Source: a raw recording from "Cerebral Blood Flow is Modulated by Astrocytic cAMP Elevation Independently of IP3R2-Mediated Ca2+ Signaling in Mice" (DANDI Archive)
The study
The authors ask whether raising cAMP in mouse cortical astrocytes, which wrap the brain's blood vessels, changes vessel diameter, and whether this needs calcium release through IP3R2. bPAC, a bacterial enzyme that makes cAMP under blue light, is expressed in astrocytes by AAV.

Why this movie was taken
It is one of many recordings, from several mice and with different pulse lengths, of astrocyte calcium around bPAC activation. Nobody chose it for what it shows. A female C57BL/6j mouse, 10 weeks old, under ketamine-xylazine, is filmed from above the somatosensory cortex with a one-photon macroscope. A red astrocytic calcium indicator brightens as calcium rises; vessels are dark and single cells are not resolved. Left: fluorescence. Right: smoothed change from the first 14 s (grey none, white brighter, black dimmer; ±58.8%). A 1 s blue pulse is expected at about 14 s, but is not stored or clearly visible in this file. The clip is an excerpt, 0 to 89.4 s, 150 frames 0.6 s apart, each averaging 3 raw frames. Scale not recorded. Motion and bleaching are uncorrected; blood volume, movement and bleaching also change brightness.

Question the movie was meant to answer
Does astrocyte calcium signal across the cortex change around the blue-light pulse, and if so when, where and in which direction?

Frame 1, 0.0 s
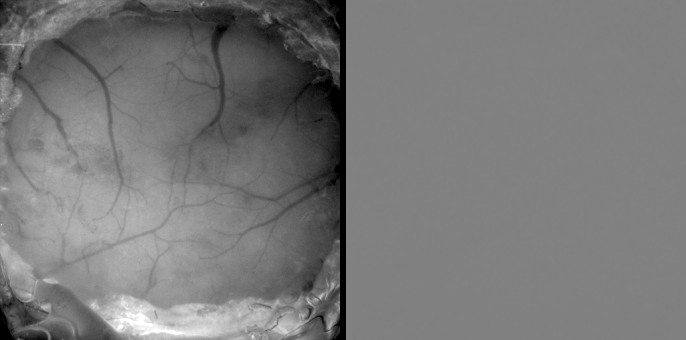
Astrocytes fill this patch of somatosensory cortex as a near-continuous network, their endfeet wrapping the vessels that dive into the tissue. Here they report calcium through a red indicator whose pooled glow, blurred across many cells and probably weighted to the upper layers, forms the haze between the vessels. Pial arteries and veins branch across the surface as dark trees because haemoglobin absorbs the light; the thick trunks entering from the window's edges may include veins, but brightness alone cannot sort them.

In astrocytes generally, Gq-coupled receptors make IP3, which opens IP3R2 on the endoplasmic reticulum and releases calcium, while cAMP runs a partly separate pathway through PKA and Epac. bPAC lets blue light raise cAMP directly, so the experiment asks whether that alone recruits calcium and then alters vessel diameter.

At this moment, before the expected pulse, the cortex sits close to its baseline: the change map is evenly grey, with no region standing apart from the first-14-s average. Ketamine-xylazine probably keeps astrocyte calcium quiet. The uneven resting glow, including dim patches near the vessels on one side, need not mean differing calcium; indicator expression, overlying blood or illumination could each produce it.

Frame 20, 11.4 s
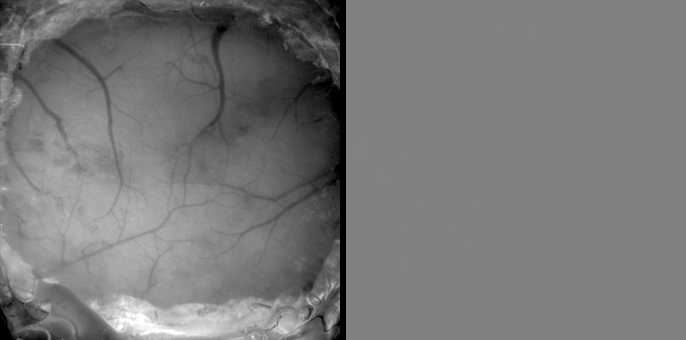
The astrocyte network stays at rest through these first 11 s: the change map remains evenly grey at every moment, and the vessels keep their outlines, so no calcium wave, local hotspot or obvious change in vessel diameter precedes the expected pulse. The flat map is partly built in, since these seconds belong to the reference they are compared with, but a sizeable transient within the window would still have stood out.

This does not mean that every astrocyte is silent. In other work, spontaneous calcium events are often brief and confined to fine processes or endfeet, and such unsynchronised events would average away in a signal pooled over many cells; anaesthesia probably makes them rarer still. The dim patches beside the vessels hold their shape and contrast, which favours fixed causes such as overlying blood or uneven expression over ongoing calcium activity. Any later widespread change will therefore start from a steady baseline.

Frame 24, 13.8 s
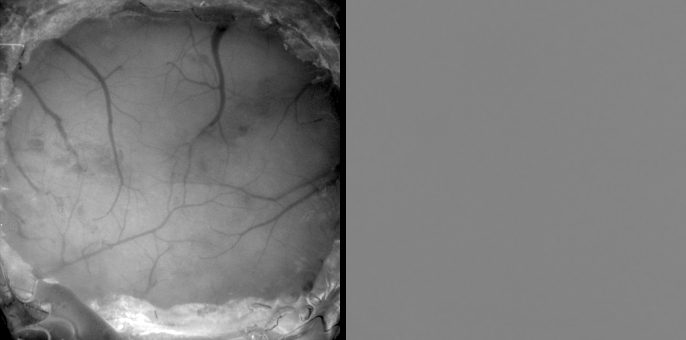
The astrocytes show no calcium response that can be recognised up to the expected pulse. The change map stays featureless to 13.2 s, and in the last frame it lightens by only about 1.5 to 2%, equally over tissue, pial vessels and the rim outside the window. The rim should hold no indicator-bearing astrocytes, so neither a calcium rise nor a direct effect of blue light on the indicator explains this even shift well. Stray blue light reaching the camera as the pulse begins near the end of this frame fits best, though a flicker in illumination would look the same.

If the pulse is starting now, bPAC would begin making cAMP within the astrocytes, but this indicator does not report cAMP. Any calcium response that depends on PKA, Epac or IP3R2 would probably need further time to build. The pial vessels show no obvious change in calibre.

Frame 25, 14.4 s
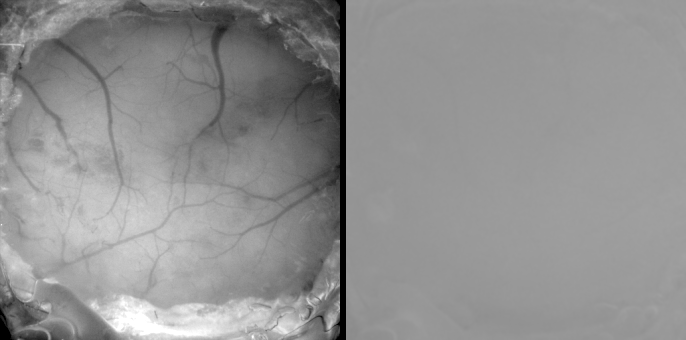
The cortex and its surroundings brighten together within one 0.6 s step, by roughly a tenth judging from the map's grey level, so most of this jump probably does not come from astrocyte calcium. The lift covers tissue and pial vessels alike, and it also reaches the rim outside the window, where no indicator-bearing astrocytes are expected. A calcium rise or a change in blood volume should instead follow the living tissue and its vessels.

The timing fits the expected 1 s pulse, which makes added light or light-excited fluorescence the likeliest cause, although the pulse itself is not recorded. This also favours the light-related explanation for the faint shift at 13.8 s.

If the pulse is on, bPAC is probably making cAMP in the astrocytes, unseen by this indicator. A small early calcium response could be hidden under the offset, so the test is what remains once it ends. The pial vessels keep their calibre.

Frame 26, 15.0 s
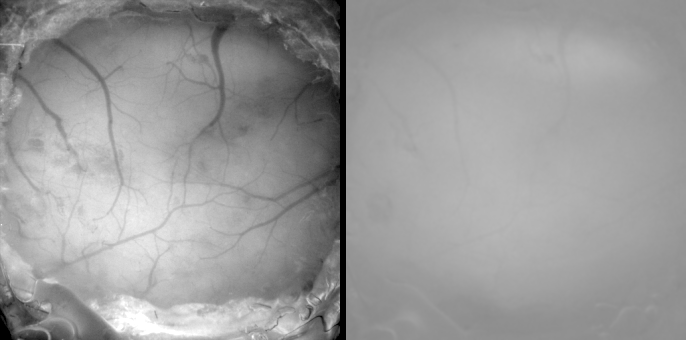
The astrocytes probably begin a widespread calcium rise here, because the new brightening follows living cortex while the light offset outside it recedes. Most of the rim falls from about 9-11% to 7-8% above baseline, as expected if the pulse ends partway through this frame, yet most of the exposed cortex climbs from about an eighth to a fifth or more. With the offset shrinking, the true tissue gain is larger than the map's difference. Several pial trunks now show in the change map as lines that rose less than the tissue beside them, as expected if the signal comes from indicator-bearing cells around and beneath the vessels.

The rise is strongest in two places, the central cortex and a band beside the thick trunk at the window's upper edge. The side of the window farthest from the side trunks lags. Because it appears broadly within 0.6 s, near-simultaneous activation fits better than a wave spreading from one site; stronger light delivery toward the centre could favour that territory. cAMP-driven, IP3R2-dependent release is possible but untested here, and blue-light photoactivation of the indicator, which transiently brightens some red sensors without calcium (PMC4846379), could also produce a tissue-bound increase. The pial vessels show no clear calibre change, so dilation or constriction is unlikely to explain it.

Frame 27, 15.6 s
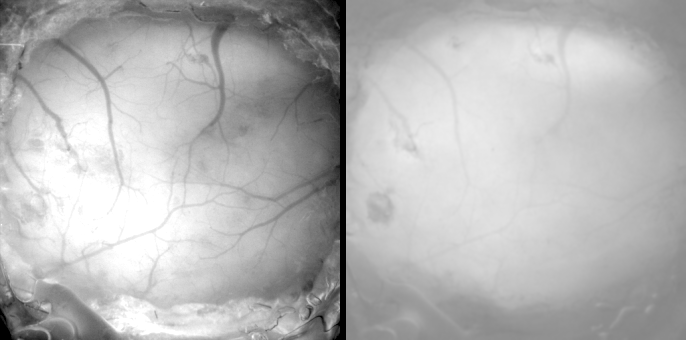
The astrocyte calcium rise steepens across nearly the whole exposed cortex. The average gain over baseline roughly doubles in 0.6 s, from about a fifth to nearly two fifths, and the tissue between the two side trunks is now highest, at almost half above baseline, with the band beside the upper trunk close behind. The side farthest from them reaches only about 29%. No front travels outward from any of these territories, so the astrocytes probably respond in parallel to a shared trigger rather than relaying a wave.

Light-evoked cAMP engaging calcium release is plausible, though IP3R2 is untested here. An arousal-linked noradrenaline surge could also be this synchronous, but anaesthesia makes that less likely. The rim farthest from the bright cortex has dropped to about 4% above baseline, so the added light is largely gone while the cortex accelerates, which fits direct photoactivation less well. The rim nearer the bright cortex rises instead, probably with light scattered from it.

The pial trunks and the rounded patch near one edge rise less, consistent with overlying blood or sparse indicator. The vessels keep their calibre, so calcium changes before any visible vascular response.

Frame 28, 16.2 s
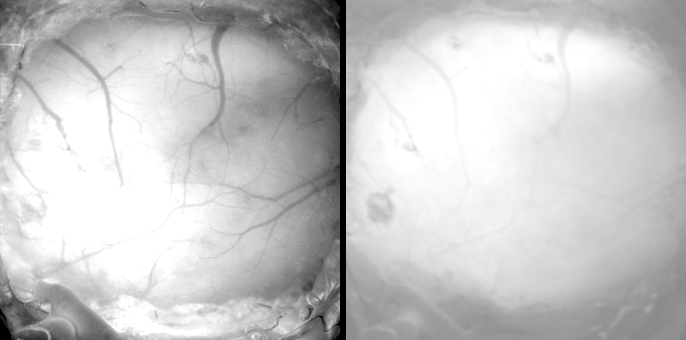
The astrocyte calcium signal keeps climbing, now unevenly. Cortex around the two trunks on one side and beside the upper trunk reaches or nears the map's ceiling of about 59% above baseline, while the opposite side rises to only about 37% and the lower cortex to a little over 40%. All brighten in the same step and no moving edge separates them, so graded response strength, from uneven bPAC or indicator expression or from light delivery, probably explains this better than a wave. Clipping hides the true peak and any slowing in the strongest territory.

The added light should have ended before this frame, so continued growth favours a process that outlasts it, such as cAMP-triggered calcium release, over direct photoactivation alone. The rim rises again too, in step with the cortex and most where the cortex beside it is brightest. Light scattered from the glowing cortex explains that better than lingering stimulus light.

Pial trunks and the rounded patch still lag. Fine vessels fade where the fluorescence saturates, which is not evidence of constriction; the clearly visible trunks keep their calibre.

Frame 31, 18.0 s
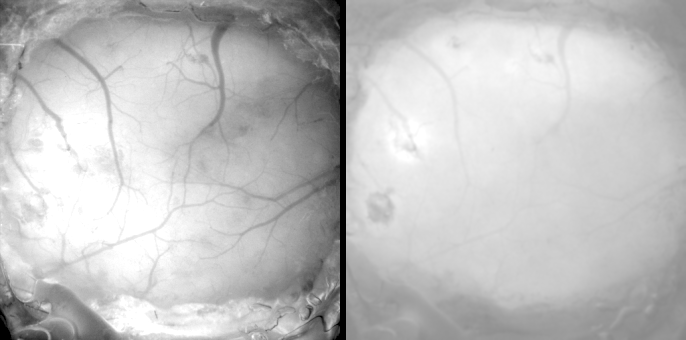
The astrocyte calcium signal has passed its peak and is starting to fall across the cortex. It crests at about 16.2 to 16.8 s, roughly 2 s after the first field-wide brightening, then most tissue dims together from 17.4 s, though it is still around 35 to 50% above baseline. Release is probably weakening, perhaps as IP3 receptors inactivate, while SERCA and plasma-membrane pumps clear calcium; indicator unbinding also shapes the decay.

The astrocytes around the broken-looking end of one side trunk stay at the map's ceiling longest, within a territory that shrinks between 17.4 and 18.0 s. This is probably a stronger response emerging from clipping rather than a new event. Dense expression near a viral injection site or local tissue irritation could explain it; the resting glow there is not dim, so a low baseline is not inflating the change.

Fine vessels reappear as the glow recedes, supporting the view that their fading was not constriction. The visible trunks show no clear calibre change.

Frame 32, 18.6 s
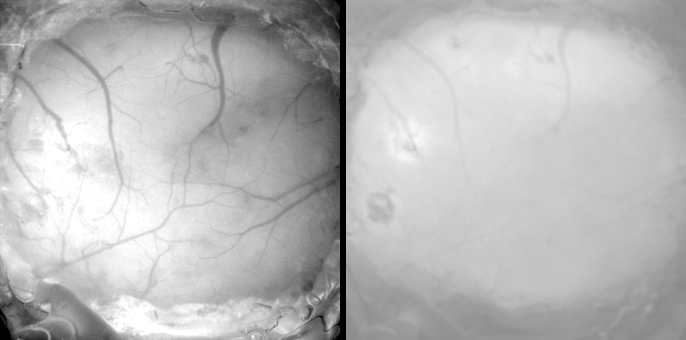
The astrocytes keep clearing calcium, and the fall is now steady and shared across the cortex. Most tissue drops from roughly 36-49% to 32-43% above baseline in 0.6 s, with the stronger half still ahead and no edge of decline crossing the window. Such parallel decay suggests each territory is removing its own calcium, probably through SERCA and plasma-membrane pumps, after release weakened everywhere at about the same time.

The astrocytes around the broken-looking trunk end have come off the map's ceiling and dim with their neighbours, yet remain the brightest site. This supports a larger fractional response there rather than a separate later event, perhaps from dense expression or local irritation.

Increased blood volume could also darken the tissue by absorbing light, but the visible pial trunks do not widen by as much as a twentieth of their diameter. Dilation of unresolved vessels cannot be excluded, and whether the signal returns to baseline or undershoots it is still open.

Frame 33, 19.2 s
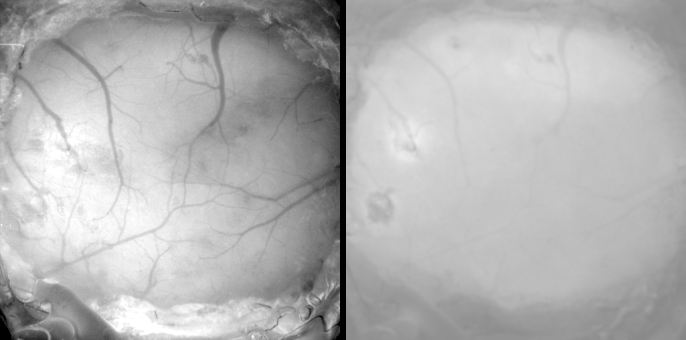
The astrocytes continue to clear calcium, with no second release and no spread. Most of the cortex loses roughly another 3 to 5 percentage points in 0.6 s, settling at about a third above baseline. The pial trunks stand out less in the change map because the tissue beside them has dimmed more than they have. That is the reverse of the rise and fits a fading signal from the indicator-bearing cells. The trunks themselves look unchanged in calibre, so this loss of contrast does not indicate constriction.

The centre stays dimmer than the upper cortex and the broken-looking trunk end, whose bright surround also weakens in proportion. These sites probably still reflect a larger initial response rather than slower clearance.

The rim outside the window also remains above baseline but falls together with the cortex, so its glow is more likely scattered cortical fluorescence than lingering stimulus light.

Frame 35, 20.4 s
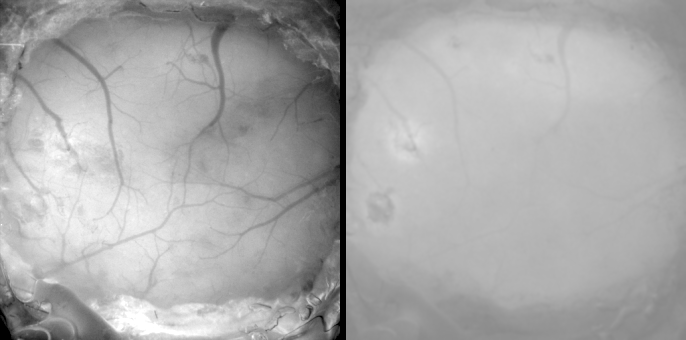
The astrocytes go on lowering their calcium, but more slowly. The central cortex loses only about 5 percentage points over 1.2 s and still sits a little under a third above baseline. Slowing is expected as calcium extrusion and indicator unbinding approach rest, although residual release or lingering cAMP could also hold the signal up; in cultured neurons, responses to cAMP made by bPAC after a brief flash take about 10 s to halve (PMC8522238). The upper cortex and the surround of the broken-looking trunk end dim in step and remain brightest, so no second event appears.

The pial trunks continue to lose contrast in the change map as the neighbouring tissue dims, so the simple pattern holds: the vessels stand out only by as much as the astrocytes around them glow. The trunks do not widen, and nothing here suggests that dilation has begun in the visible vessels.

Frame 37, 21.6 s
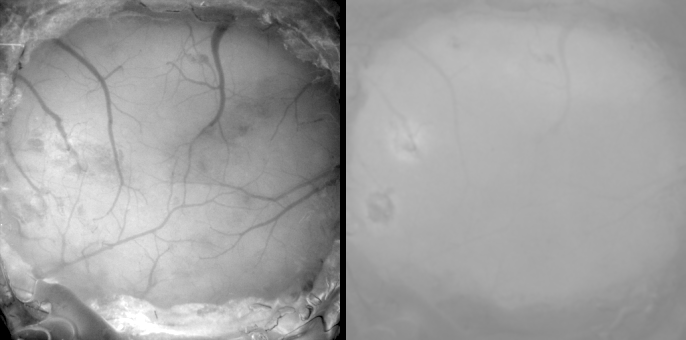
The astrocytes keep lowering their calcium across the whole window, at about the same pace as in the previous interval. The central cortex loses roughly another 6 percentage points over 1.2 s and now sits about a fifth above baseline. The decline continues without a plateau, so pumps are probably still outpacing any residual release, even if cAMP persists.

The upper cortex and the surround of the broken-looking trunk end remain brightest but stand out less, as territories with larger initial responses would while recovering in parallel.

The fine branches, lower pial vessels and upper trunks all fade further in the change map as the surrounding astrocytes dim. No trunk visibly widens. The rim remains mildly raised but is falling with the cortex, as scattered fluorescence from the recovering tissue would.

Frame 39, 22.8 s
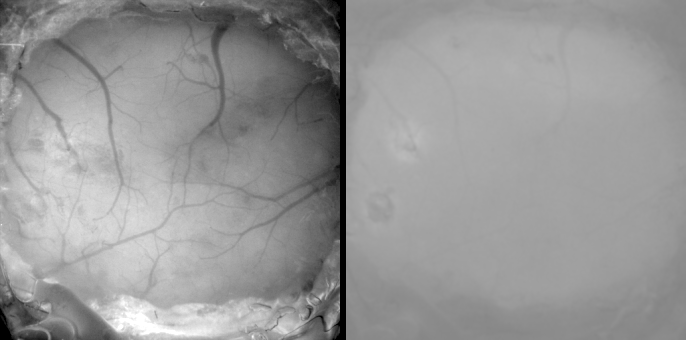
The astrocytes keep returning toward their resting calcium, with no second release. The central cortex loses roughly another 4 to 5 percentage points over 1.2 s and sits a little under a fifth above baseline, about a third of its peak. The signal in the centre has therefore halved within about 4 to 5 s of the crest. This pace fits calcium pumps working against fading release, though slow indicator unbinding could lengthen the decay and bleaching or extra blood could shorten it.

The upper cortex and the surround of the broken-looking trunk end fade with the rest but stay ahead, so the original pattern of response strength persists. The rim falls at nearly the same proportional rate as the cortex, which points to scattered cortical light rather than a fixed light offset hiding beneath the tail. The pial trunks stay faint in the map and keep their calibre, so a delayed vascular response is still not visible.

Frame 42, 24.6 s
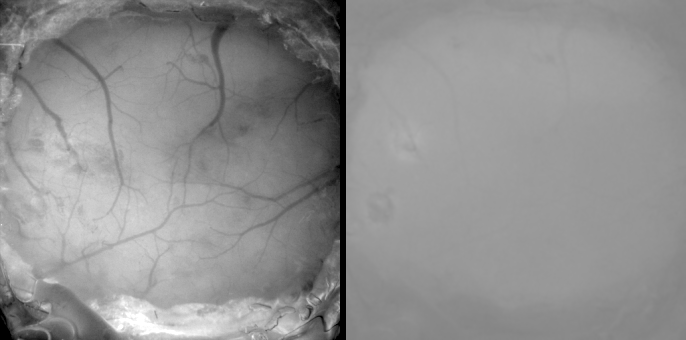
The astrocytes continue toward resting calcium, now more slowly. The central cortex loses only about 4 percentage points over 1.8 s and remains roughly an eighth above baseline. A shallowing tail is expected as the calcium gradient left for the pumps to clear shrinks and the indicator unbinds, although weak residual release driven by lingering cAMP would look similar.

The upper cortex and the surround of the broken-looking trunk end still lead by a small margin while fading with the rest, so no new release site appears. The upper territory's rather straight lower boundary does not follow a vessel, and a similar band appears in other mice of the study. Light delivery, optics or a shared anatomical border could therefore contribute to its lead.

The rim remains slightly raised but keeps falling with the cortex, so it probably carries scattered cortical glow and leaves most of the excess over cortex to the indicator itself. The upper trunks are now faint in the map and the pial vessels keep their calibre, giving no sign of delayed dilation or constriction.

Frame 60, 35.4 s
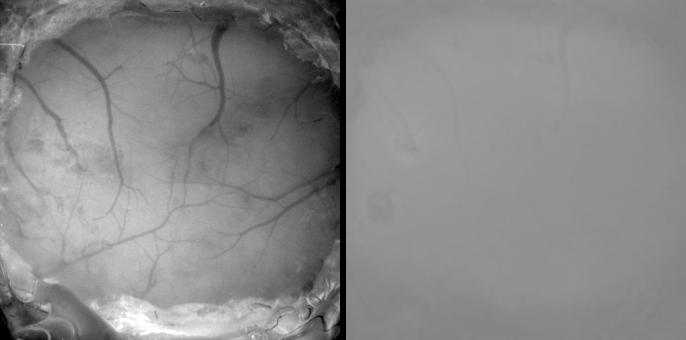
The astrocytes have cleared most of their calcium and the recovery has nearly flattened: over these 10.8 s the central cortex falls by only about 4 percentage points, to just under a tenth above baseline. The descent is not smooth, pausing at about 12% from 25 to 28 s before stepping down by 1 to 2 points. A fast fall over several seconds followed by this slow tail suggests that pumps removed the bulk release quickly, while weak continued release under lingering cAMP, or a slow change in the indicator after blue light, holds up the remainder. Bleaching would lower the signal, so it does not explain this residue, and the slightly raised rim is still falling along with the cortex, more like scattered glow than a lasting light offset.

The bright surround of the broken-looking trunk end fades in proportion to the neighbouring tissue and remains a few points ahead of it, without any rebound, fitting a stronger response that recovered with the rest. The upper cortex keeps a slight lead. The rounded patch stays faintly darker, and no pial trunk visibly changes calibre.

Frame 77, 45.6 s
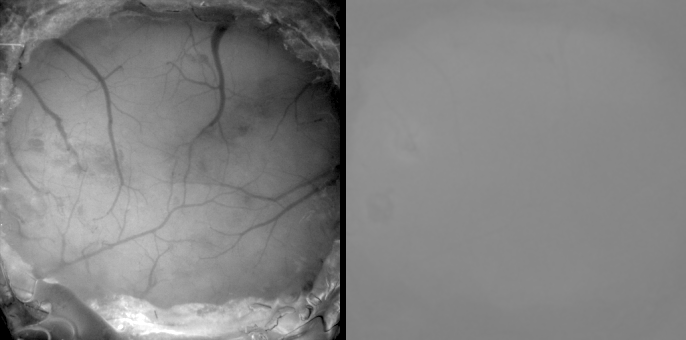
The astrocytes are now close to resting calcium, with no second release. The central cortex falls from just under a tenth to about a twentieth above baseline over 10.2 s, but most of that loss comes in one step: the signal holds near a tenth until about 42 s, then drops by some 3 points across the cortex within 3 s. The upper cortex keeps only a trace of its lead, and the surround of the broken-looking trunk end and the rounded patch fade toward their neighbours, as expected when the astrocytic signal that set these regions apart runs out.

Slow calcium clearance as cAMP is degraded could lower the tail, but a shared step is less easily explained by clearance or bleaching alone; a small shift in blood volume, tissue position or ongoing astrocyte activity could add it. The rim dips less, which argues against a simple lamp change. No undershoot has appeared, and the pial trunks keep their calibre about 30 s after the expected pulse; changes in finer or deeper vessels would escape this view.

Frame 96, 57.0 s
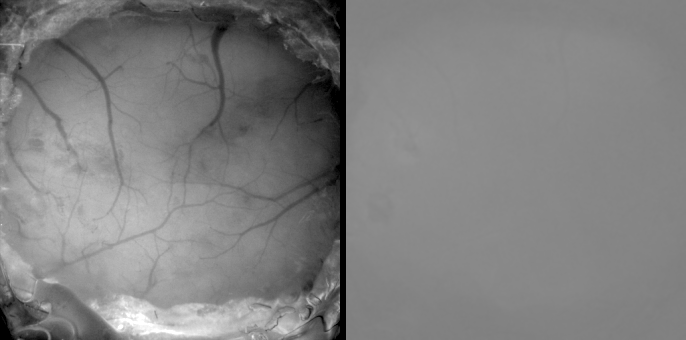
The astrocytes hold close to resting calcium, and the downward drift has become too slow to separate from small frame-to-frame variation. The central cortex stays around a twentieth above baseline from 45.6 to 57.0 s, with no second release, clear oscillation or undershoot. About 43 s after the expected pulse, any remaining cAMP is therefore not driving a renewed calcium rise that this pooled signal can detect; whether cAMP itself has returned to rest cannot be seen.

The upper cortex no longer leads the centre, but the surround of the broken-looking trunk end still stands a few points higher, and the rounded patch and upper trunks leave faint traces in the map. The rim has returned to within about 1% of baseline, so the cortical residue is not simply a field-wide light offset. Weak residual calcium could maintain it, but slight tissue movement, altered blood absorption or a lasting change in the indicator could too. The pial trunks and their side branches keep their calibre, so no late dilation or constriction is visible at this resolution.

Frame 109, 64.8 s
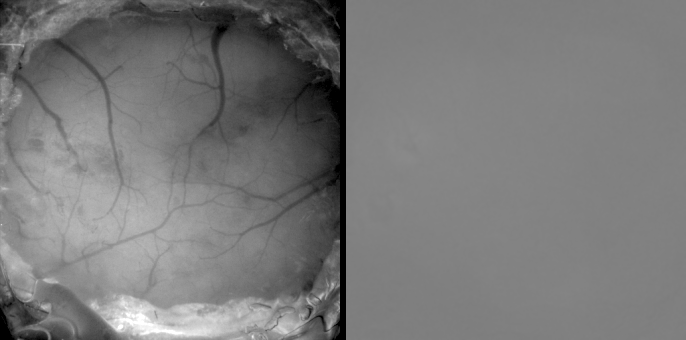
The astrocytes settle still closer to their pre-pulse calcium level, with no second release. The central cortex slips from about a twentieth above baseline to about 2 percentage points above it. Most of that loss comes in a small step between about 60 and 63 s, so the drift paused at 57.0 s rather than ended there.

The regional traces fade too: the upper cortex is now no brighter than the centre, and the upper trunks and rounded patch almost vanish from the map. This makes the permanent indicator change or lasting tissue shift considered at 57.0 s less likely in those places, and fits the last of a slow recovery. The rim darkens as well, but by less than half as much as the cortex, so a lamp change cannot account for most of the drop; recovery, bleaching of the indicator or a little extra blood could.

A faint lighter mark persists by the broken-looking trunk end, from slight movement or a little residual signal. No undershoot is evident, and the pial trunks keep their calibre.

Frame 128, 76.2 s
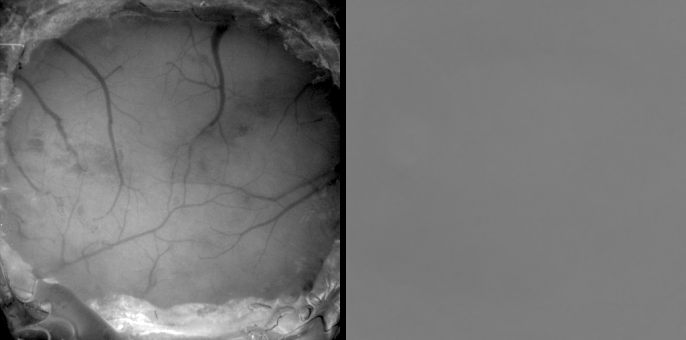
The astrocytes' pooled signal has crossed its pre-pulse level, with no second release about 60 s after the expected pulse. It holds within a point of baseline from about 69 to 74 s, then steps down by some 2 points, leaving the centre about 1% and much of the surrounding cortex 1 to 3% below the starting average. The rim darkens by less than a point over that step, so lamp drift is at most part of it. Bleaching contributes an unknown amount, but the signal was flat before the pulse, and bleaching alone would not be expected to speed up now. A slight undershoot in calcium, from pumps driving it below rest or stores left depleted, or a little extra blood are both possible.

Because any bleaching lowers the signal, crossing the original brightness does not prove that calcium has returned exactly to rest: a small residue could be masked. The faint lighter mark by the broken-looking trunk end weakens but lingers, too slight to separate from movement. The pial trunks keep their calibre, so no late vascular response is visible at this scale.

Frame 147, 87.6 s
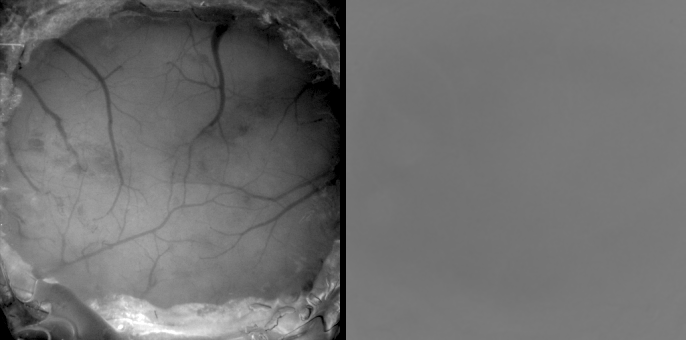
The astrocytes show no second release more than 70 s after the expected pulse, and their pooled signal now lies clearly below the pre-pulse average. Much of the cortex sits about 4 to 6% under baseline, reached by an uneven downward drift of roughly a third of a percent per second since about 72 s. The rim darkens by only about 2%, so a lamp drift may not explain everything, and the side of the cortex that responded most strongly is darkest. Indicator bleaching would also be weighted toward the cortex, but the signal barely drifted before the pulse, so steady bleaching alone does not account for a fall this steep. Calcium held below rest by pumps or depleted stores, or a rise in blood volume, could look the same. The trunks, however, neither widen nor gain contrast as added surface blood might make them do. The undershoot is real in the signal, and its cause is unproven.

The mark by the broken-looking trunk end is barely visible, and the pial trunks keep their calibre to within a few percent. The detectable calcium response thus remains one transient, broad and upward, with most of its recovery finished within about 20 s.

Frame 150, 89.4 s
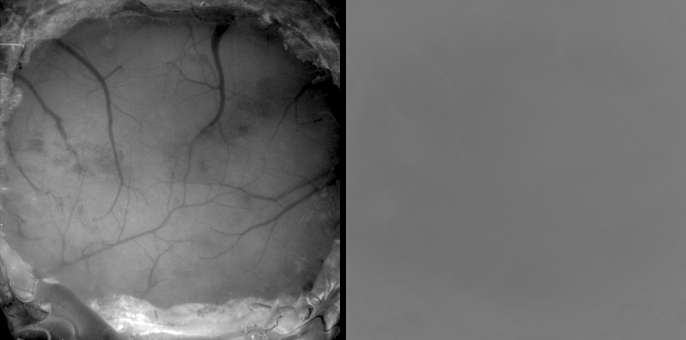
The astrocytes do not switch behaviour over these last 1.8 s: their pooled signal slips about another point, to nearly 6% below the pre-pulse average, with no second release. The trunks persist in the change map as faint lines slightly lighter than their surroundings, meaning that the tissue has dimmed more than the vessels, as a fall in the indicator signal would produce; no pial trunk changes calibre. Bleaching, calcium below rest or a little extra blood in unresolved vessels could each contribute to the deficit, and this recording cannot separate them.

The recording therefore shows one broad, upward astrocyte signal starting around the expected pulse, cresting about 2 s later and mostly recovered within about 20 s, strongest in a few territories and without a travelling front. cAMP-triggered calcium release is a plausible cause, but this movie alone cannot separate it from a direct effect of blue light on the indicator. Nor can it test IP3R2, or rule out diameter changes in small or deep vessels.

